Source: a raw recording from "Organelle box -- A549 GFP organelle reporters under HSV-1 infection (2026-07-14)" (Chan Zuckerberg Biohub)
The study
Live A549 human lung adenocarcinoma cells, each well carrying one GFP-tagged organelle marker, are left uninfected or infected with mCherry-tagged herpes simplex virus 1 (HSV-1) at MOI 3 and filmed on a spinning-disk confocal.

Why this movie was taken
It is one field of an infected well (D2) in a collection that pairs organelle reporters with infection; this marker has 32 infected fields and 18 uninfected ones. Nobody chose it for its content, so it may be uneventful. Top left: GFP marker, listed as EDC4 (P-bodies), but the name is doubtful: the pattern matches ATG101 (autophagosome formation sites) on other plates, so lines may have been swapped. Top right: label-free phase, one plane. Bottom left: viral mCherry, which fills infected cells, one plane. Bottom right: Hoechst (DNA), one plane. Six frames at 0, 3, 6, 9, 12 and 15 h after virus addition; 0.351 µm per pixel. GFP is a maximum projection that may not span the full cell depth. Fluorescence is shown at gamma 0.7 with fixed contrast; the brightest parts can saturate. Bleaching, drift and focus are uncorrected. Cells can move, divide or detach unseen between frames.

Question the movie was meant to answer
Do the GFP pattern, cell shape, nuclear DNA stain and viral mCherry signal change over 15 h after virus addition, and if so, when and in which cells?

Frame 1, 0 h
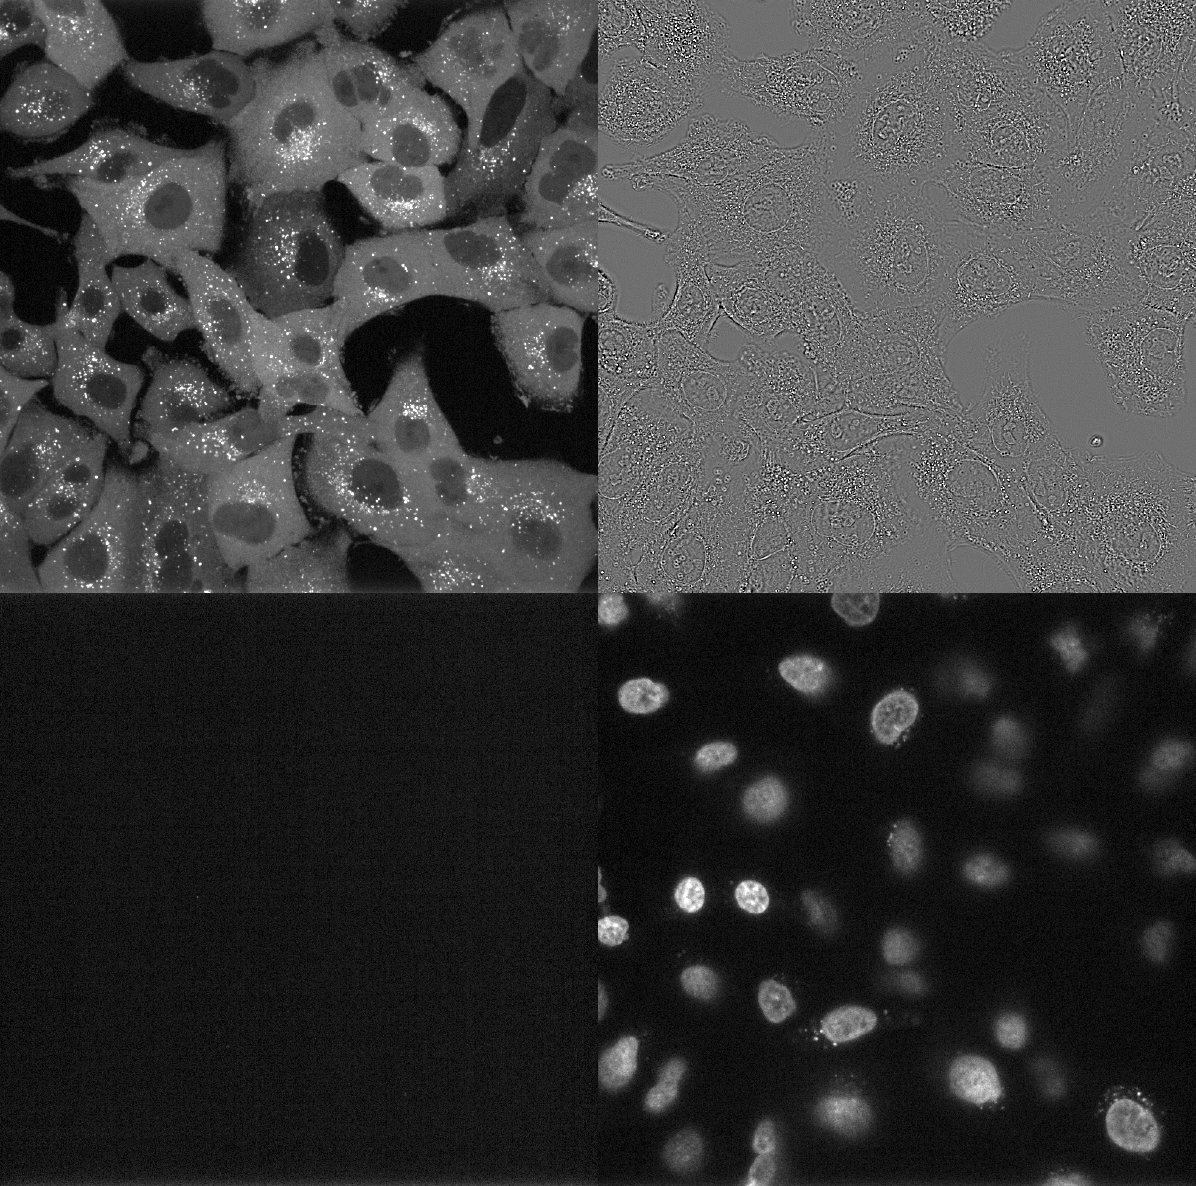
These A549 lung carcinoma cells form a patchy, well-spread epithelial sheet that is about to meet HSV-1. In other work, the virus fuses with the cell, its capsids travel along microtubules to nuclear pores, and viral DNA is transcribed and replicated in the nucleus, displacing host chromatin (PMC6832731). The reporter's identity matters: EDC4 scaffolds mRNA decapping in P-bodies, which the viral RNase vhs could disturb, whereas ATG101 belongs to the ULK1 complex that starts autophagosomes. HSV-1 is reported to restrain that pathway through ICP34.5 binding Beclin 1, but this varies with cell type, and basal autophagy largely persisted in several productive infections (PMC4403807).

At 0 h the cells show no sign of infection. Viral mCherry is at background, as expected before viral gene expression, so virus may already be bound without being seen. The GFP protein is mostly soluble in the cytoplasm and largely excluded from nuclei, with many puncta per cell, often crowded on one side of the nucleus. That abundance and clustering fit a membrane-associated pool better than the fewer, scattered P-bodies usually seen, but do not settle the identity. Cells remain flat with clear nucleoli, and in-focus nuclei have textured chromatin; the blurred ones lie outside the Hoechst plane. Two small neighbouring cells have compact, bright nuclei, perhaps recent daughters. Hoechst-positive specks beside some nuclei already exist, so they cannot later be credited to infection.

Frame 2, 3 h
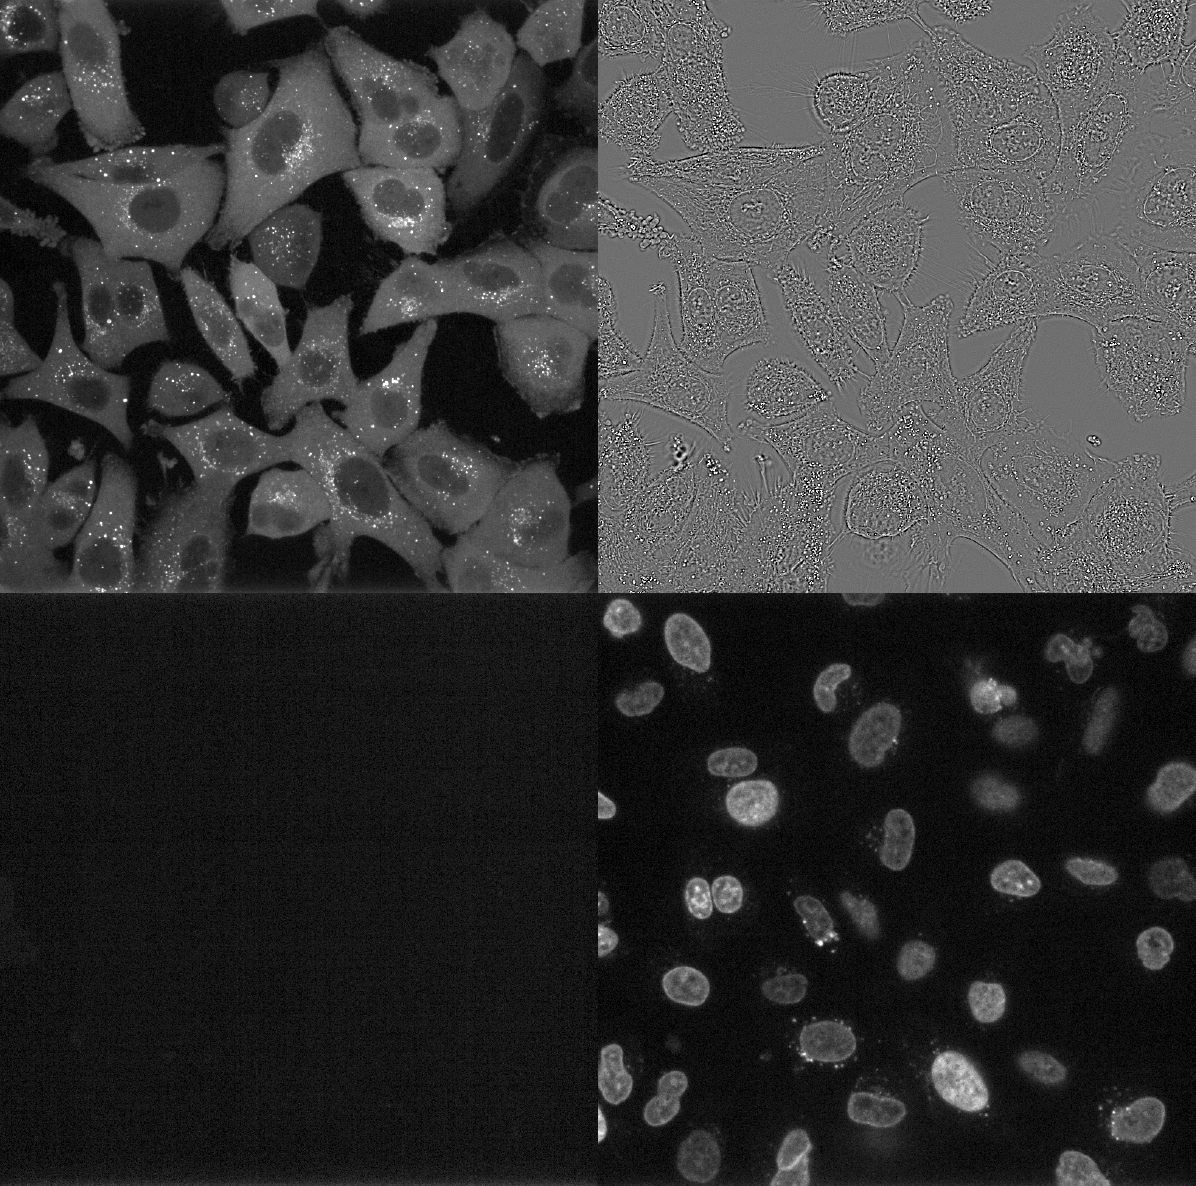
The cells are loosening from one another and contracting before viral expression is clear. Neighbours that shared broad contacts at 0 h are now separated by gaps; many are narrower or angular, with spiky retraction fibres, and a few have rounded up. Cell cover falls from about 79% to 66% of the field without loss of nuclei, so cells are shrinking their footprint rather than detaching. This suggests weakened junctions and actomyosin pulling in the edges. Three uninfected fields of this experiment spread instead over the same 3 h, so imaging alone is an unlikely cause; early infection, or something added with the virus, fits better.

Viral mCherry stays at background except for a barely detectable haze over what look like two touching cells cut by the left edge, probably the first expression. Its absence elsewhere does not exclude virus already in nuclei.

GFP puncta look fewer or dimmer in many cells, though perinuclear clusters persist. The cytoplasm has dimmed too, and puncta also thin out in two of the three uninfected fields, so bleaching or thicker cells extending beyond the projection may contribute alongside real disassembly. Most nuclei are sharper because focus improved, and they show no consistent chromatin displacement. The two small bright nuclei have moved closer together, with no clear boundary between their cells; fusion cannot be inferred.

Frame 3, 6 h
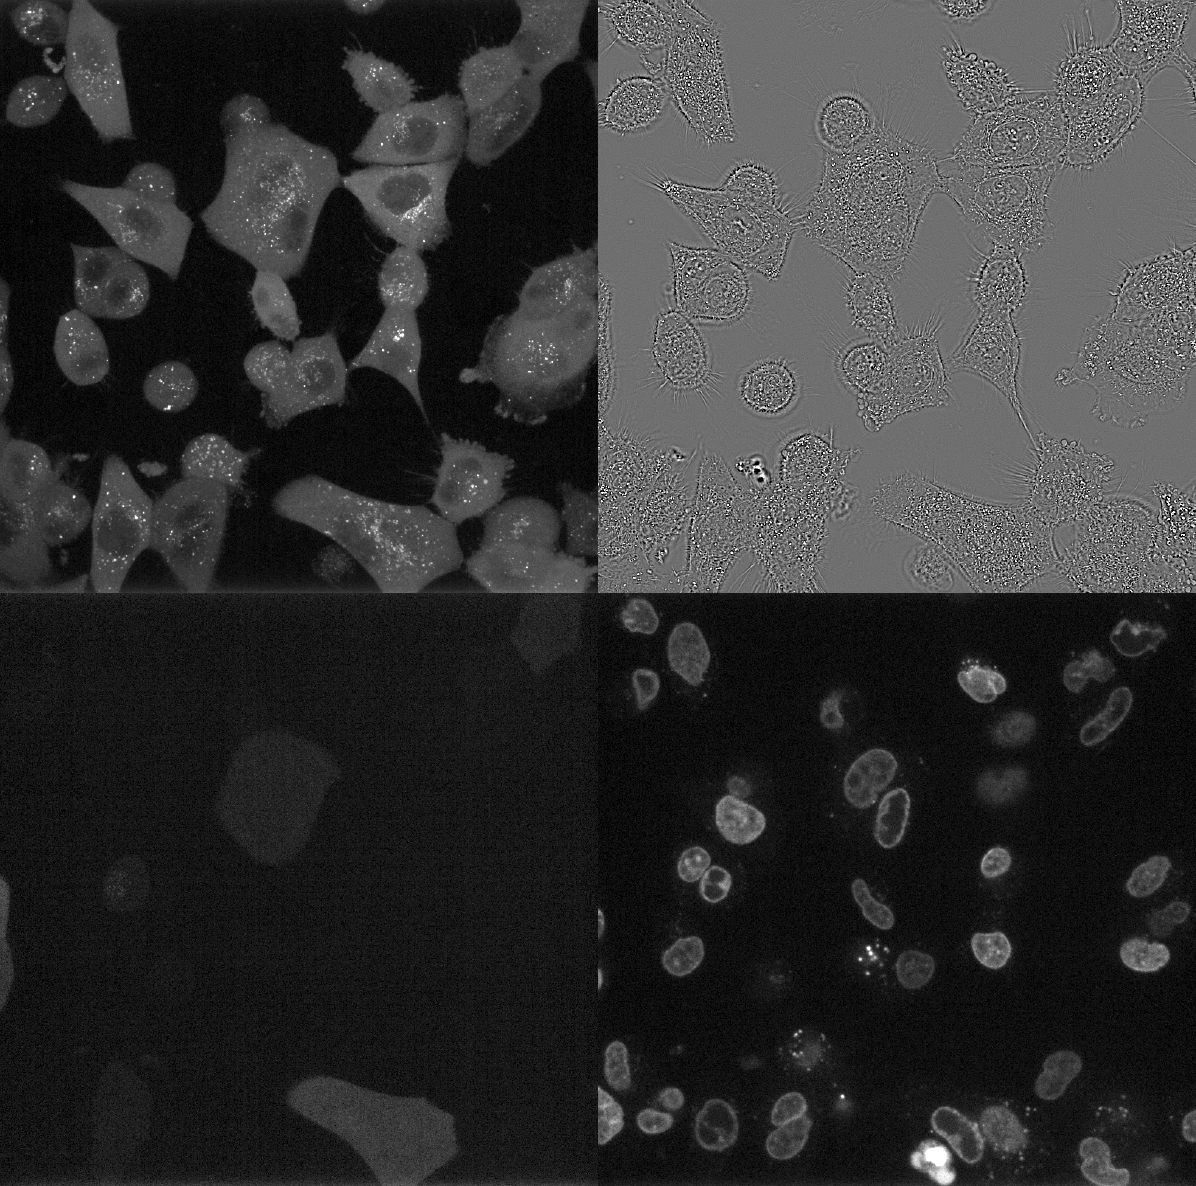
HSV-1 has now reached detectable gene expression in a minority of cells. The left-edge cells are clearly mCherry-positive, supporting their 3 h haze as real early expression; one elongated cell is also distinct, while a large central cell and a few others are faint, one small cell already holding mCherry granules. Several positive cells contain nuclei with hollow interiors and Hoechst at the rim, as expected if viral replication compartments are pushing host chromatin outward.

The central and elongated cells each enclose two nuclei within one continuous outline. In the central cell those nuclei lay in two separate cells at 3 h, and GFP and mCherry now run evenly across the shared cytoplasm, so viral cell-cell fusion is more likely than division, though the merger itself fell between frames. The nucleus from the smaller cell is already hollow while its partner is textured, as if the two began infection at different times. The elongated cell's history is less clear.

Contraction has outrun visible expression: cells cover only about 43% of the field, and many mCherry-negative cells are rounded on retraction fibres. Uninfected fields keep spreading, so these are probably infected below detection or responding to the inoculum or infected neighbours. One faint-GFP remnant has intensely condensed, clumped DNA, suggesting cell death.

GFP puncta persist in mCherry-positive cells, finer and more spread in the two largest, so early infection has not dissolved them. Fewer are resolved per cell than before, and fewer than in uninfected fields, but rounding stacks them and complicates counts.

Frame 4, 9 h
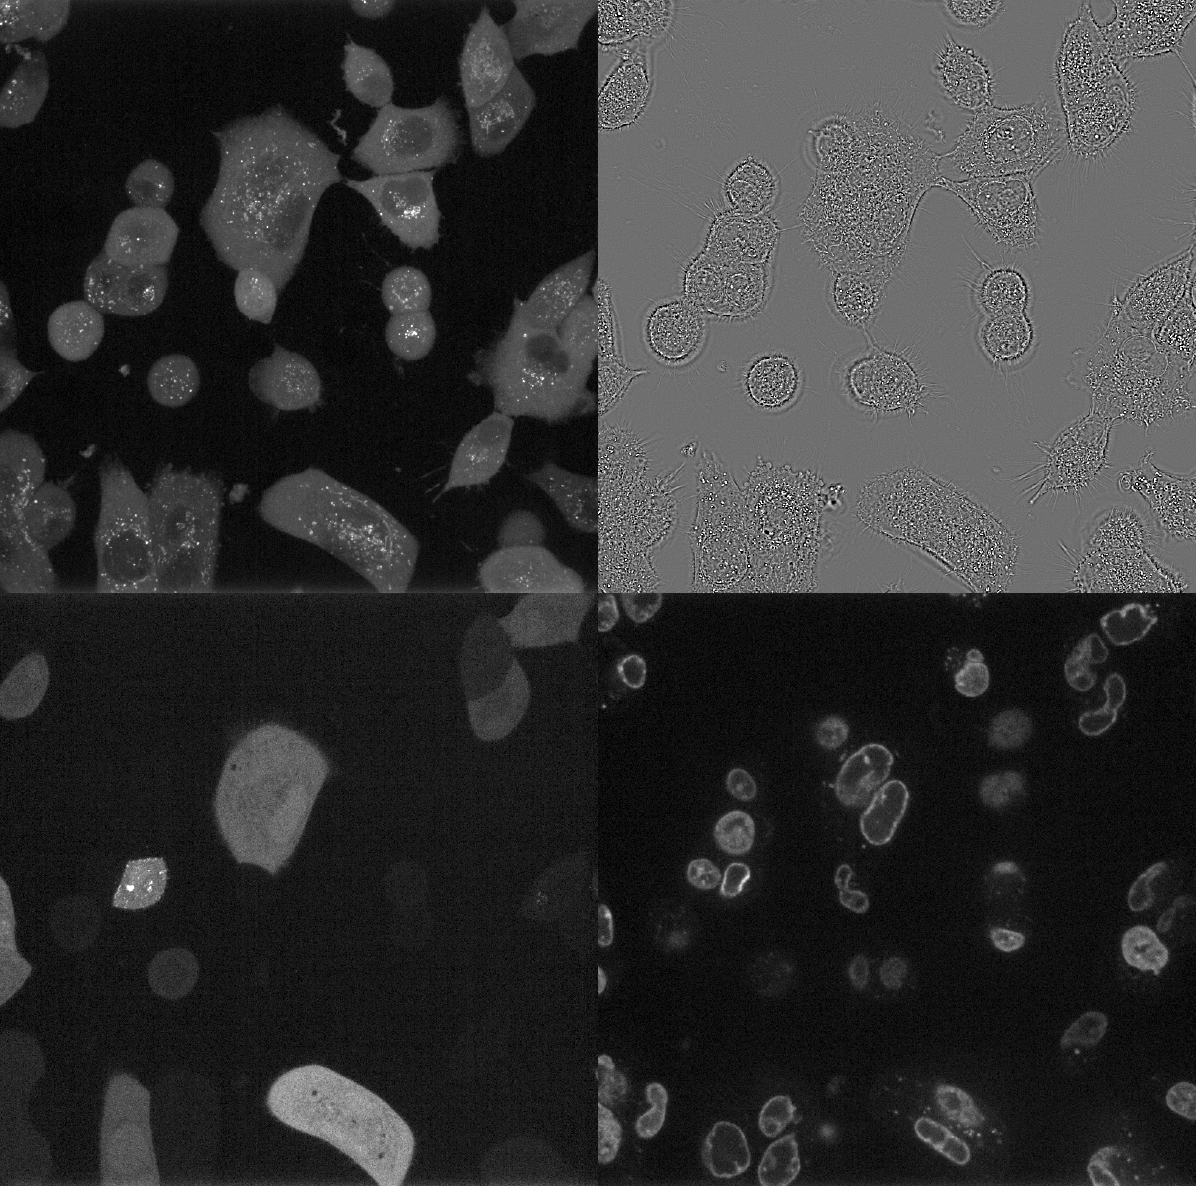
HSV-1 gene expression has intensified steeply: viral mCherry has risen about five- to eightfold in the elongated and large central cells and is now detectable over more than half of the cell area, still at very unequal levels. This staggering probably reflects different viral doses and start times; with another mCherry-tagged HSV-1, onset varied by more than 3 h between cells (PMC5671993). Sharp mCherry steps between touching neighbours show that contact has not merged them. That includes the two small, tightly apposed nuclei, where only the cell with the hollow nucleus is bright, arguing against fusion there. Its mCherry granules could be viral assemblies or degradative vesicles.

Both nuclei in the central cell are larger in section, by roughly a fifth to a quarter, and more rim-stained, consistent with growing replication compartments pressing chromatin outward. The one that hollowed first already holds about 20% more mCherry than the cytoplasm, so viral product is starting to collect there. In the brightest, elongated cell one bilobed nucleus is rim-stained while the other keeps textured chromatin. Some faintly positive cells were rounded and negative at 6 h, supporting infection below detection for those, yet the brightest cells stay spread, so rounding does not track viral output.

GFP puncta persist in the brightest cells. The elongated cell also has short threads curving beside its nucleus, which suits membrane-associated structures better than P-bodies, though puncta moving during acquisition could look similar.

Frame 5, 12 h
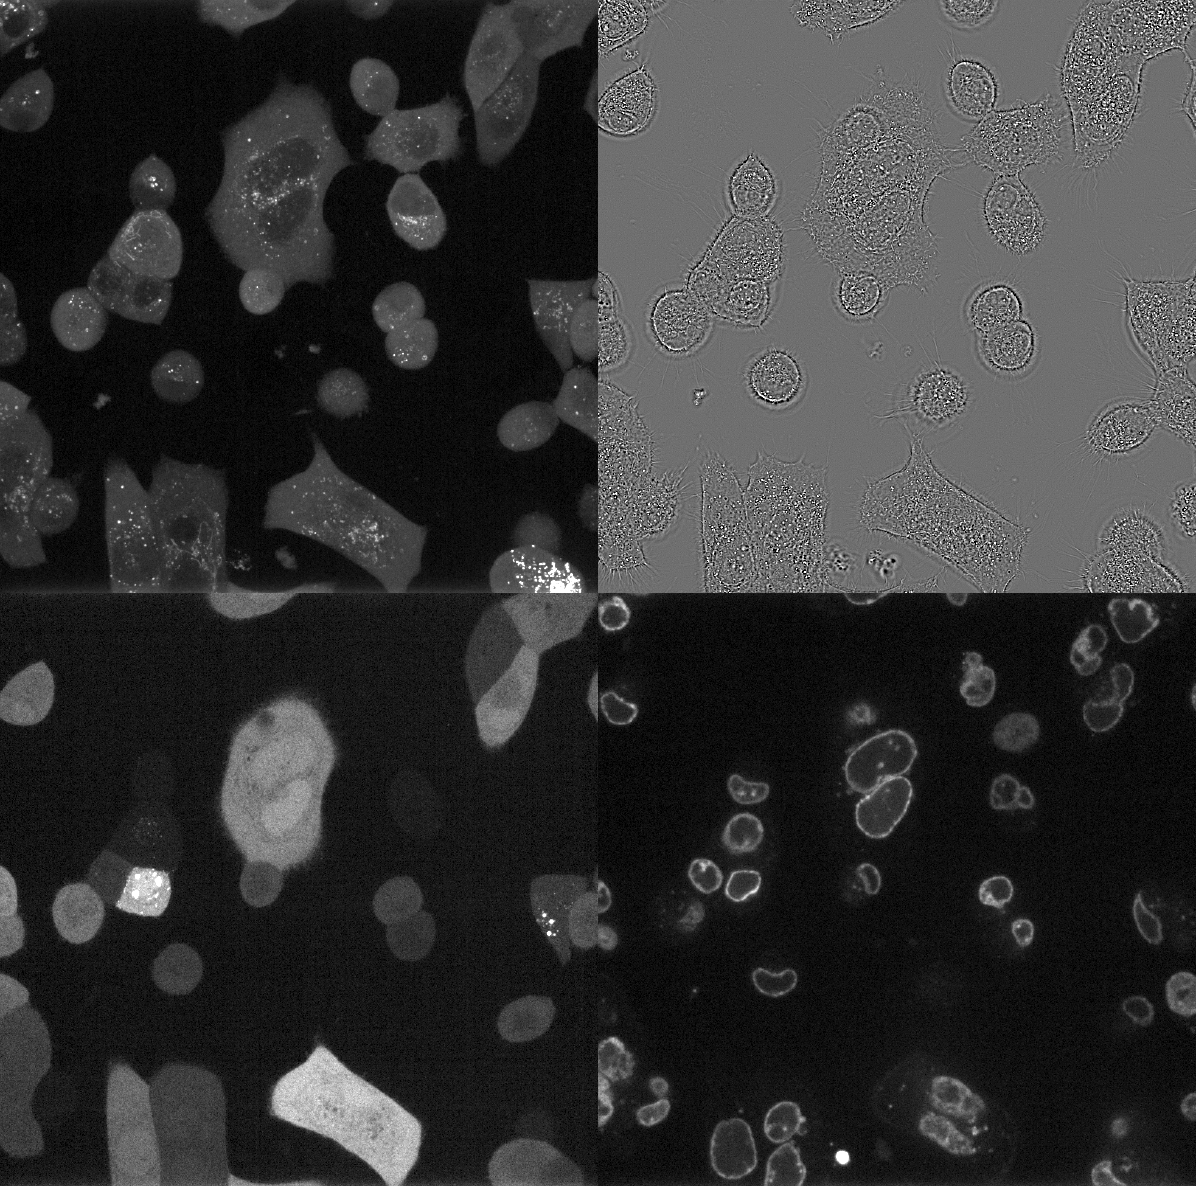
HSV-1 has moved from patchy expression to nearly field-wide infection. Most cells now carry viral mCherry, including the paired round cells and the former spindle cell at the right, which has rounded, although a few, among them one spiky round cell, remain at or near background. Levels still step sharply between touching neighbours.

In the central cell, mCherry is now enriched in both nuclei, about 1.3-fold over the cytoplasm in the one that hollowed first and 1.1-fold in the other; both are larger and almost empty of Hoechst except for a thin rim and a few clumps. This suggests that viral product is collecting where replication compartments have displaced chromatin. Expression level does not predict this remodelling: several dim cells have hollow nuclei, while the brightest, elongated cell's nuclei look textured in this plane, including the bilobed one that was rim-stained at 9 h, a change that may only reflect the depth of the optical section.

GFP puncta line the cleft between the central nuclei, perhaps as swelling squeezes the cytoplasm. Two other mCherry-positive cells, one faint, have curving or branching GFP threads around their nuclei, making motion blur less likely and a membrane-associated marker more so. Large, saturated GFP bodies have appeared across two touching positive cells at the lower edge, densest over the one with less mCherry. Blocked autophagy, aggregation or material from a very bright cell beyond the edge are all possible; this is not a general response. An intensely condensed DNA body among debris suggests cell death.

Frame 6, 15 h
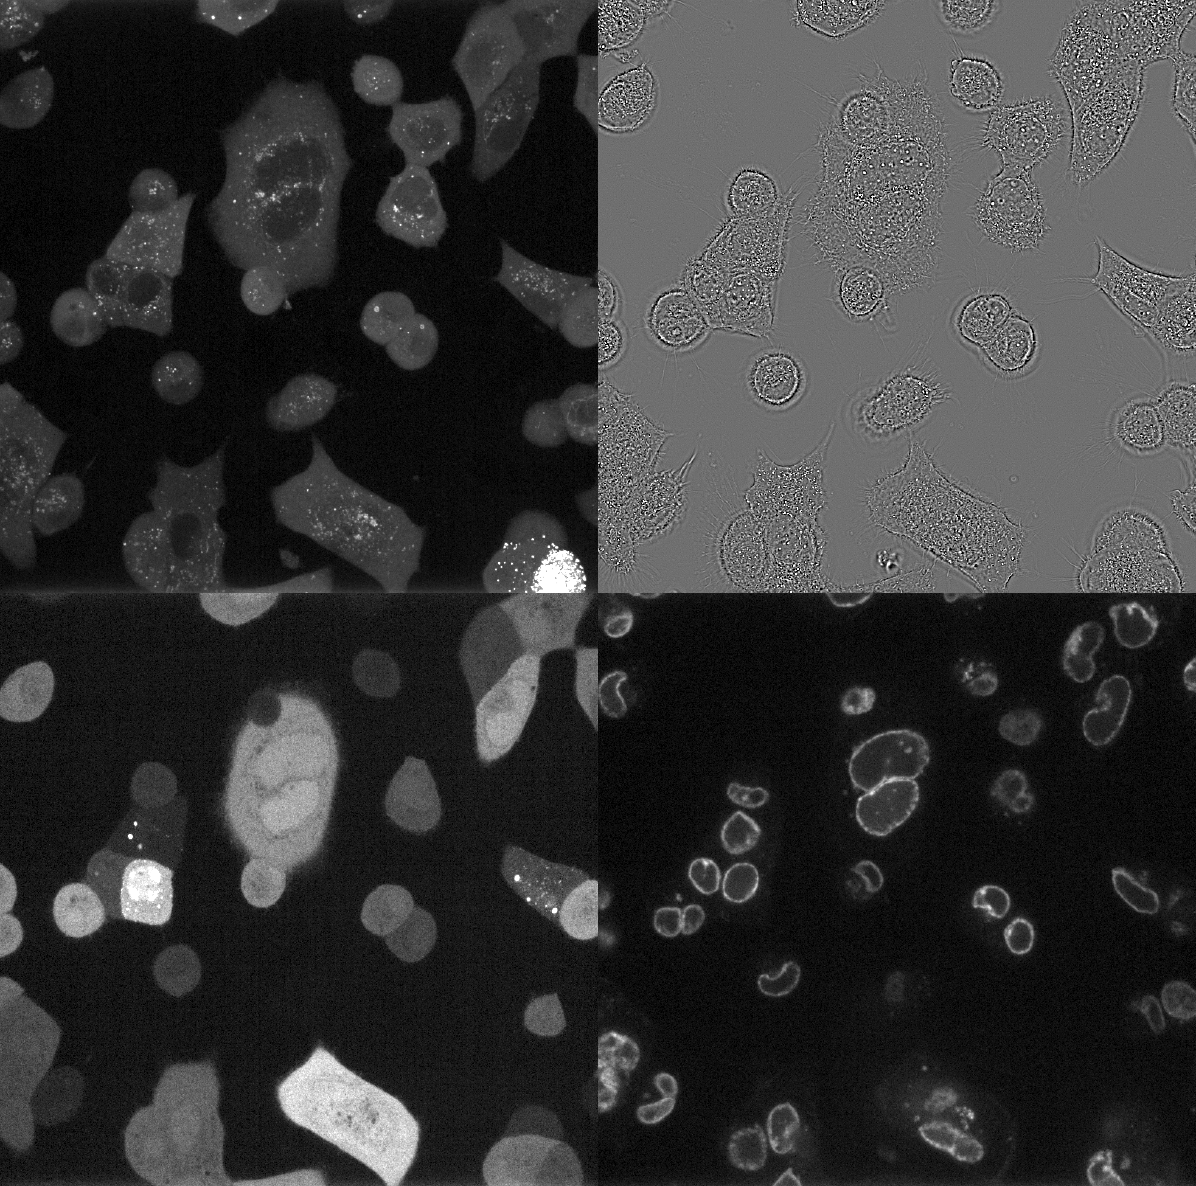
HSV-1 infection is still recruiting late cells while the early ones level off. The central and elongated cells gain only some 10-15% in mCherry, whereas nearly negative cells beside and above the central cell are now positive. The formerly round, spiky cell still lacks mCherry, yet it has elongated and partly re-spread. A late-positive neighbour has also flattened, so the early contraction is partly reversible and not simply cell death.

Viral product is collecting in more nuclei. The granular bright cell now has strong mCherry patches over its rounder, hollow nucleus, probably in replication compartments. In the elongated cell the bilobed nucleus again shows the rim staining it had at 6 and 9 h, so its textured look at 12 h was probably a matter of focal plane; the other nucleus is blurred by focus. Two lower cells now have similar mCherry levels, but a persisting outline argues against assuming fusion.

GFP puncta persist in most cells, so infection causes no general loss. The threads have gone from both cells that showed them at 12 h, leaving puncta, while a cell at the right edge with little or no mCherry now has threads looping around its nucleus. They are therefore transient in any one cell and need not follow strong viral expression. At the lower edge, the large GFP bodies have gathered into a dense mass of about 15 µm over the cell with less mCherry, with strays over its neighbour, perhaps stalled autophagy, aggregation or taken-up material.

